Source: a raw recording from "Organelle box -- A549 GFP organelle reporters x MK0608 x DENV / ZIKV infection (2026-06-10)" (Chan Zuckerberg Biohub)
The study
Live A549 human lung adenocarcinoma cells carry one GFP organelle marker and one mCherry virus reporter, with or without dengue or Zika virus, and with the viral replication inhibitor MK-0608 or its solvent DMSO. For this marker, the conditions are uninfected or Zika virus, each with DMSO or 30 uM MK-0608.

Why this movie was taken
It is one of 16 fields of well C5, Zika virus with DMSO; it was not chosen for what it shows and may be uneventful. Top left: GFP-TOMM20 (mitochondrial outer membrane), maximum projection that may not span the whole cell depth. Top right: label-free phase, one plane. Bottom left: mCherry pAL17, a ZIKV translocation sensor; from general knowledge, such sensors are anchored in the endoplasmic reticulum and move to the nucleus once cut by viral protease. Bottom right: merge, GFP green, mCherry magenta. Spinning-disk confocal, 0.352 µm per pixel, gamma 0.7, fixed contrast; bright parts can saturate. Four frames, at 0, 6, 12 and 18 h; filming began a few hours after virus was added, dose not given. Cells can move, divide or detach unseen between frames. No bleaching, drift or focus correction was added.

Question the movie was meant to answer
Do the mitochondria, the sensor's distribution and the cells' appearance change over 18 h in the virus-exposed, vehicle-treated well, and in which cells?

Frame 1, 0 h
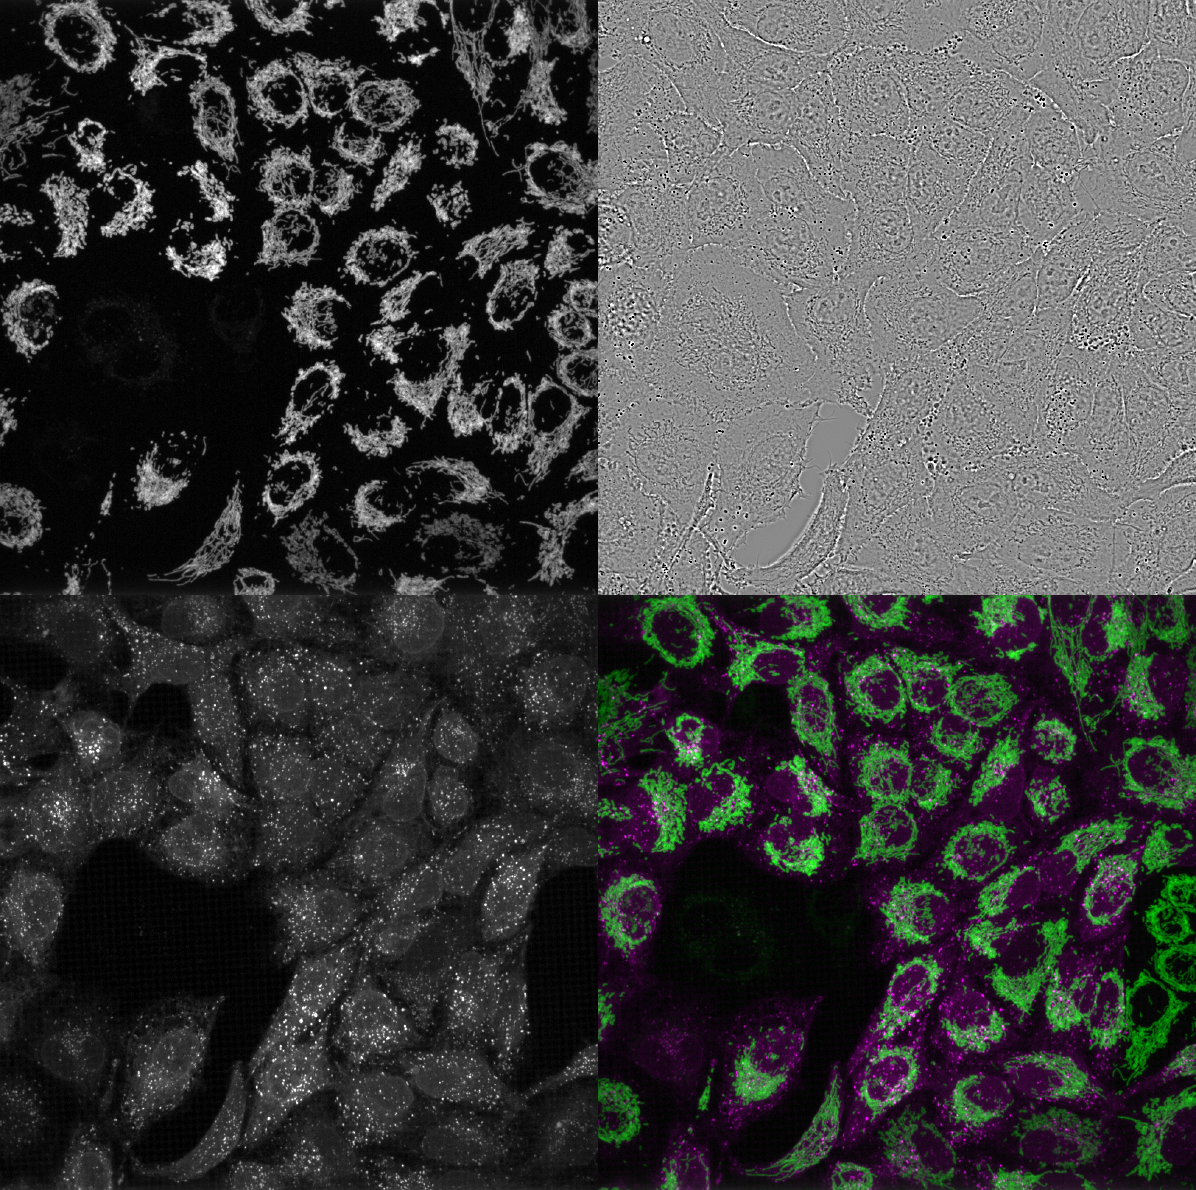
These A549 cells form a nearly confluent epithelial layer with only a small bare gap. Their mitochondria are dynamic: fusion, fission and transport along microtubules set the network's shape. Zika virus, from other work, translates its polyprotein at the endoplasmic reticulum, where the NS2B-NS3 protease cuts it and replication compartments form. The same protease should cut the sensor, releasing mCherry to the nucleus. DMSO does not block replication, so the movie asks which cells become productively infected and whether their mitochondria change.

At the start, most cells look healthy: TOMM20 outlines tubular networks wrapped around the nucleus, drawn into long parallel filaments in spindle-shaped cells. A few cells hold shorter, more clumped mitochondria, which could be ordinary variation, stress or, less probably, early infection. The sensor is diffuse through cell bodies with many bright puncta, perhaps aggregates or lysosomal mCherry. Some nuclei are as bright as their cytoplasm or slightly brighter, but none stands out strongly, so widespread cleavage is not evident. That fits an early stage but cannot show who is infected.

Expression is uneven. A very large, spread cell in phase has almost no TOMM20 or sensor signal, and a cluster at one edge has TOMM20 without sensor; in these cells, the sensor cannot report infection.

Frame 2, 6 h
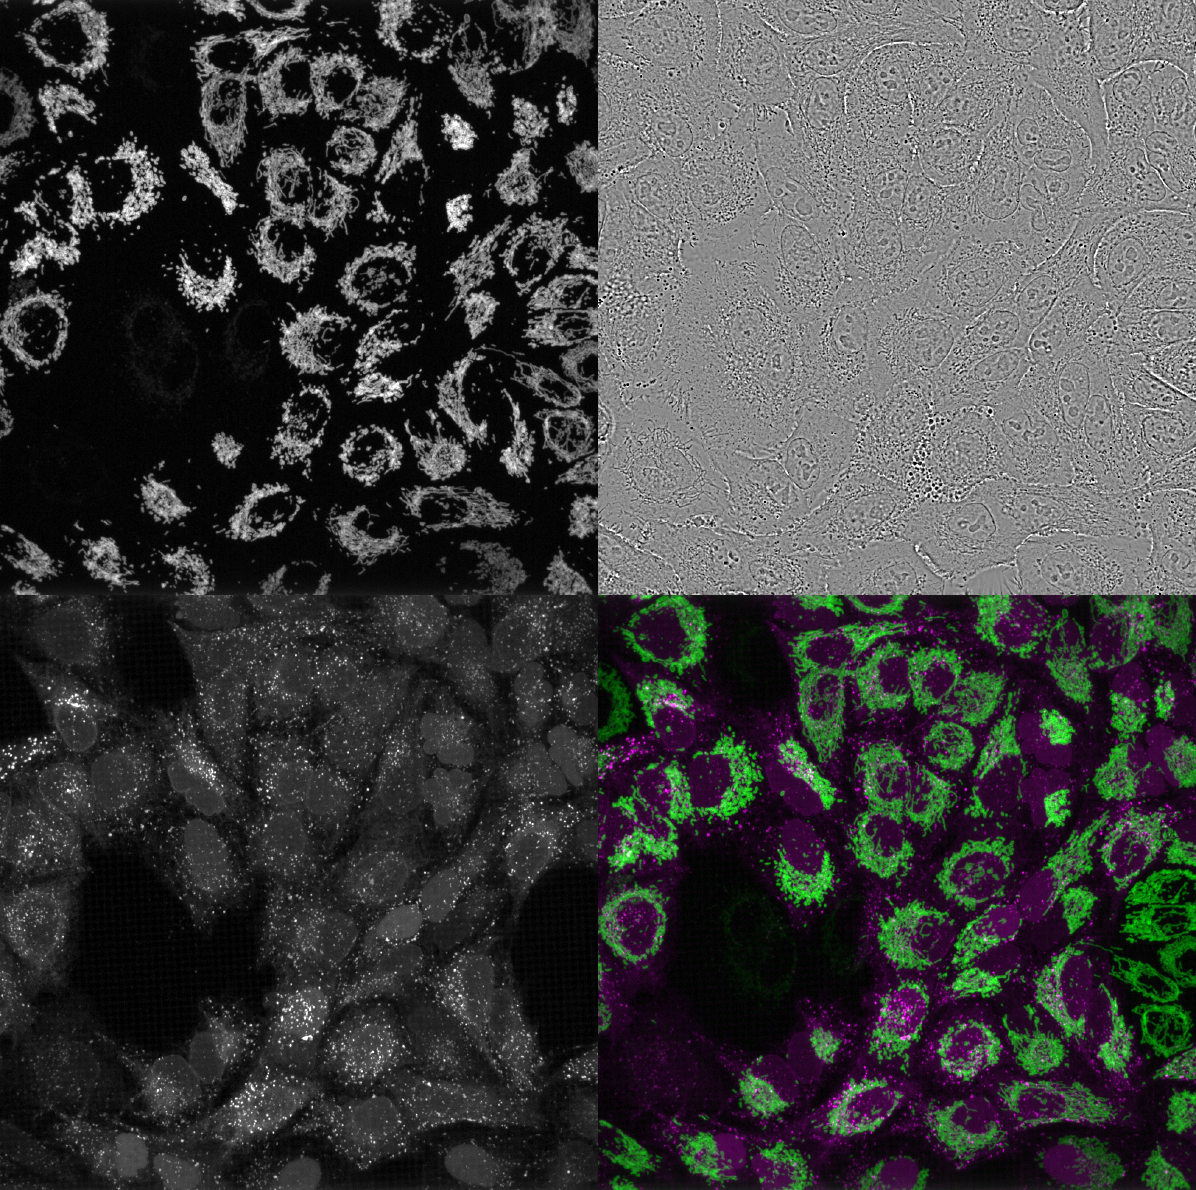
Zika protease has probably become active in a subset of cells: several nuclei now stand out as smooth bodies brighter than their own cytoplasm, scattered through the layer, as expected if cut sensor releases mCherry into the nucleus. Most of the rise is moderate, about two to two and a half times the surrounding signal in the cells measured, and many neighbours still have sensor spread through cytoplasm and puncta, so infection appears asynchronous. Two uninfected fields show no comparable bright, smooth nuclei at this time, which makes ordinary background a weaker explanation.

Some of these nuclei are already lobed or notched rather than oval, and phase shows the same folded outlines, so the shape is not just uneven sensor. Pressure from growing replication membranes, crowding or abnormal division could each do this, and uninfected fields also hold occasional lobed nuclei.

Mitochondria in several bright-nucleus cells sit as a compact clump or crescent on one side of the nucleus, whereas many cells with dim nuclei keep tubular rings. Clumps and crescents are also common in uninfected cells, so position alone does not mark infection. The sensor-negative cluster at the edge keeps long filaments, but its infection status is unknown.

Cells have spread or moved into the bare gap, so the layer remains motile and shows no widespread death.

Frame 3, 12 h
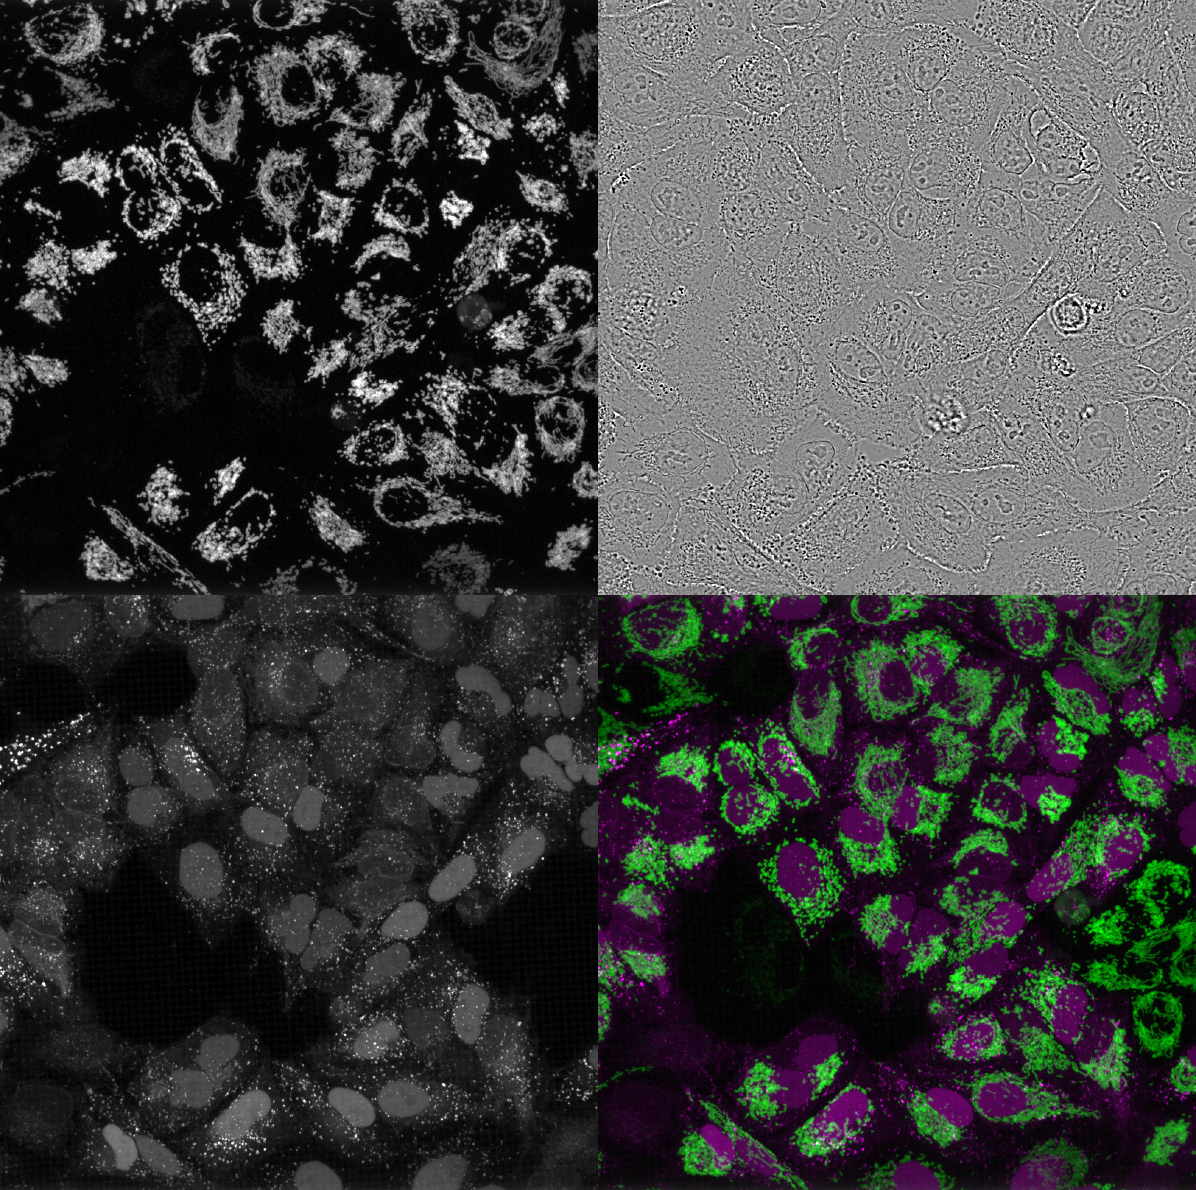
Sensor cleavage has probably spread through much of the layer: many more nuclei now outshine their own cytoplasm, commonly three to six times in the cells measured. In several of these cells the cytoplasm has dimmed as the nucleus brightened, which favours mCherry moving from endoplasmic reticulum to nucleus over a simple rise in expression. Uninfected fields still show no such change, and in Zika-exposed fields given MK-0608 nearly all nuclei remain dim at this time, so the signal probably depends on viral replication. Some neighbours here still have dim nuclei and punctate sensor, so infection remains asynchronous.

Mitochondria across the layer have become shorter and more separate, with beads and dense clumps common. Connected stretches are on average about a third shorter than at the start, a drop not seen in the uninfected or MK-0608 fields, but they are no shorter near bright nuclei than away from them. One cell's earlier crescent has become a beaded ring around its brighter nucleus, so displacement to one side is not a fixed state; a shift toward fission, or less fusion, fits better.

Many sensor-positive nuclei are now kidney-shaped or lobed, some with mitochondria packed in the hollow. In A549 cells, Zika replication vesicles can cluster on one side of the nucleus (PMC13288479), but none is labelled here.

A few rounded, granular bodies, two with hazy TOMM20, are probably dying cells or debris, cause unknown. Part of the sensor-negative cluster is also more clumped, so crowding, stress or unreported infection may contribute.

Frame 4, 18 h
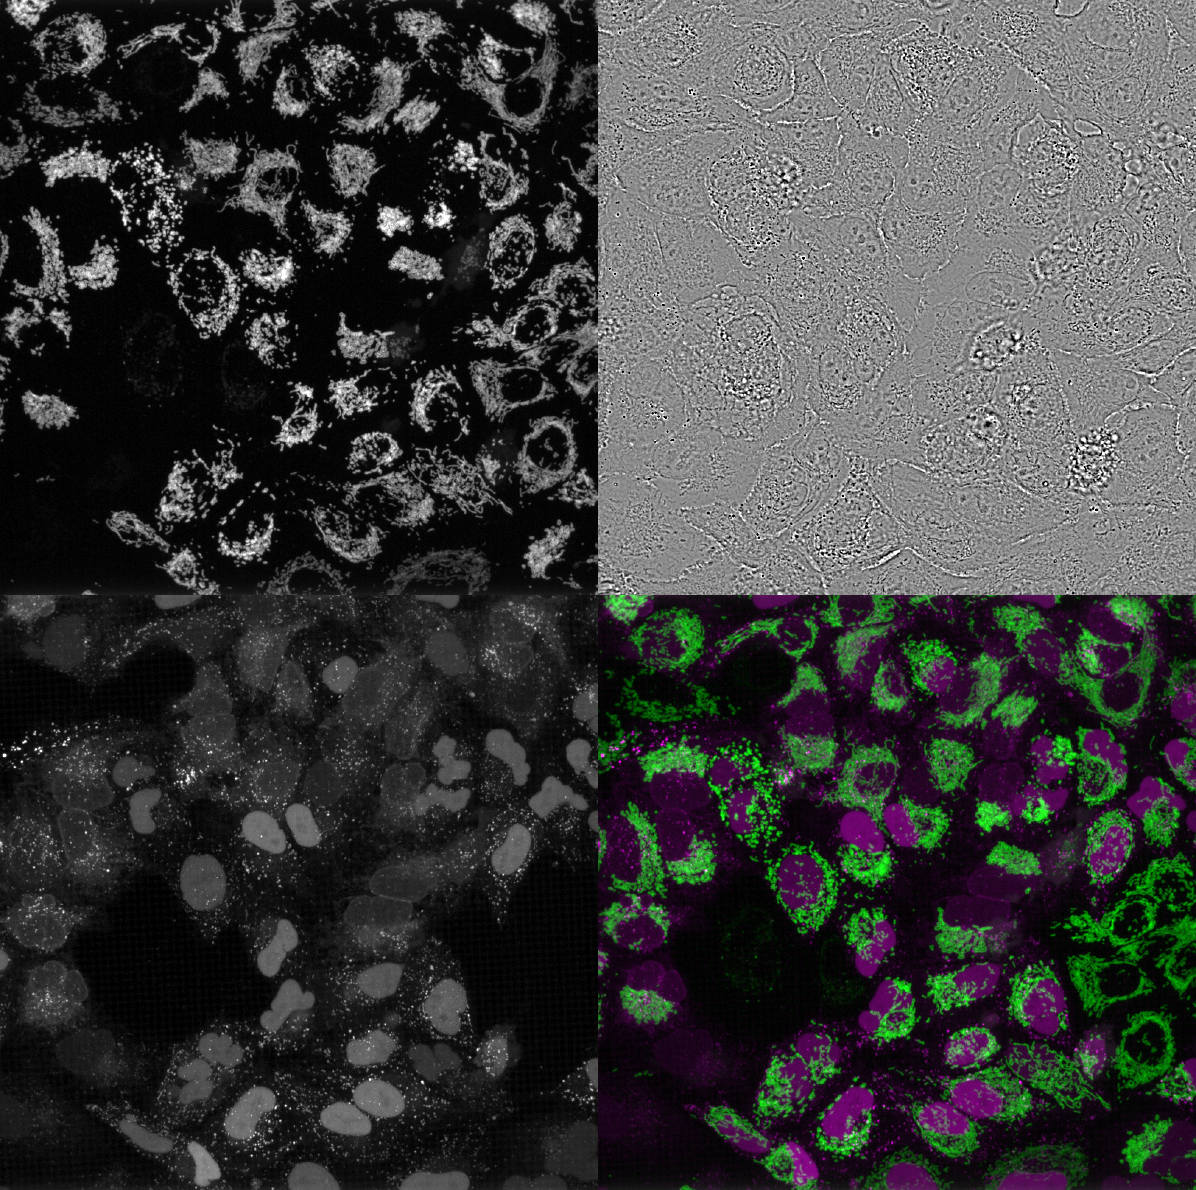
Sensor cleavage continues to build up: most nuclei that were bright six hours ago are brighter still, or stand out more because their cytoplasm has dimmed, and a few more have joined them. Dim-nucleus, punctate neighbours persist, with nucleus and cytoplasm about equal, so some cells remain uninfected, late or unable to report. If infected, the bright-nucleus cells, including the large one with a beaded mitochondrial ring, are surviving for at least six hours after brightening. In one Zika-exposed MK-0608 field, clear nuclear signal appears in many cells only now, and in another in only a few; uninfected fields still show none. That supports replication-dependent cleavage that the drug delays or reduces.

Many sensor-positive nuclei are kidney-shaped or lobed, several with mitochondria packed beside the indentation. Replication membranes may be pressing on the envelope, but crowding, abnormal division or overlapping nuclei could look similar.

One patch of mitochondria has broken into scattered, rounded, separate bodies, suggesting strong fission and perhaps swelling. It surrounds two adjoining, indented nuclei that both clearly outshine their cytoplasm, so this is one binucleate cell or two touching cells with probable protease activity. Other bright-nucleus cells keep tubules, so sensor signal alone does not predict this damage. The sensor-negative cluster again shows open tubular rings.

The large, spread sensor-dark cell, smooth in phase until now, has filled with coarse granules or vesicles, a stress response or early death that the sensor cannot link to infection. Granular bodies elsewhere are more numerous, several with hazy TOMM20, suggesting increasing death or debris, but the layer survives.

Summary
Zika virus makes its proteins and copies its RNA at the endoplasmic reticulum, where its protease should cut the sensor and free mCherry to enter the nucleus. Mitochondria meanwhile balance fusion, fission and transport. At 0 h the A549 layer was nearly confluent, most cells held tubular mitochondria, and sensor lay in cytoplasm and puncta without strongly bright nuclei. By 6 h a scattered subset had moderately brighter nuclei, some already lobed. By 12 h many nuclei outshone their cytoplasm, which had dimmed in several cells, consistent with cleavage and relocation; mitochondria had shortened across the layer, though tubules persisted. At 18 h most bright nuclei were brighter or stood out more, lobed nuclei were common, one patch of mitochondria around two adjoining nuclei was scattered and rounded, the large sensor-dark cell had turned granular, and granular bodies were more numerous. The layer survived and closed its original small gap by 6 h. Uninfected fields lacked bright nuclei, and MK-0608 fields showed them late and less, so asynchronous infection with active viral protease is the best reading, though no viral product was labelled.

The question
Largely yes. Sensor distribution changes clearly: nuclear signal rises in a subset at 6 h, becomes common at 12 h and strengthens to 18 h, while other sensor-positive cells stay dim and punctate. The typical sensor level across the field falls by about a third while the brightest regions gain, the opposite of the uninfected fields. Mitochondria fragment too: connected stretches are about a third shorter by 12 h here, with a similar fall in another field of the well and no matching fall in uninfected or MK-0608 fields. In which cells is less clear, since stretches are no shorter near bright nuclei, and clumps or crescents also occur in uninfected cells. Appearance changes through lobed nuclei from 6 h and more granular, probably dying bodies at 12 and 18 h. Sensor-negative cells, including the large spread cell and the edge cluster, cannot be scored for infection. Few fields and wells were compared, and six-hour gaps limit cell tracking.

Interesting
1. Many sensor-positive nuclei become kidney-shaped or lobed, several with mitochondria packed in the hollow. In A549 cells Zika replication vesicles can cluster on one side of the nucleus (PMC13288479) and may deform the envelope; abnormal division or overlap could mimic this. The shape is clear, the cause uncertain, and lobed nuclei also occur in uninfected and MK-0608 fields. Stain double-stranded RNA, NS3 and lamin, and count lobes per condition.

2. One large cell keeps a bright nucleus and a ring of beaded mitochondria from 12 to 18 h, whereas two adjoining bright nuclei share a patch of scattered, rounded mitochondria at 18 h. In neural stem and glioblastoma cells, Zika fragments mitochondria and lowers mitofusin 2 (PMC7785723); the timing here may vary between cells with active protease. Confidence is moderate, from few cells. Image every few minutes with a membrane-potential dye and inhibit the fission protein DRP1.

3. Sensor puncta fall by about 30% across the field from 0 to 18 h, and by about 20% in another field of the well, but by little or nothing in most comparison fields, which argues against simple bleaching. Puncta may hold uncut sensor that cleavage depletes, or mCherry in lysosomes; focus could contribute. Confidence is moderate. Measure puncta per tracked cell, label lysosomes, and test a cleavage-resistant sensor.

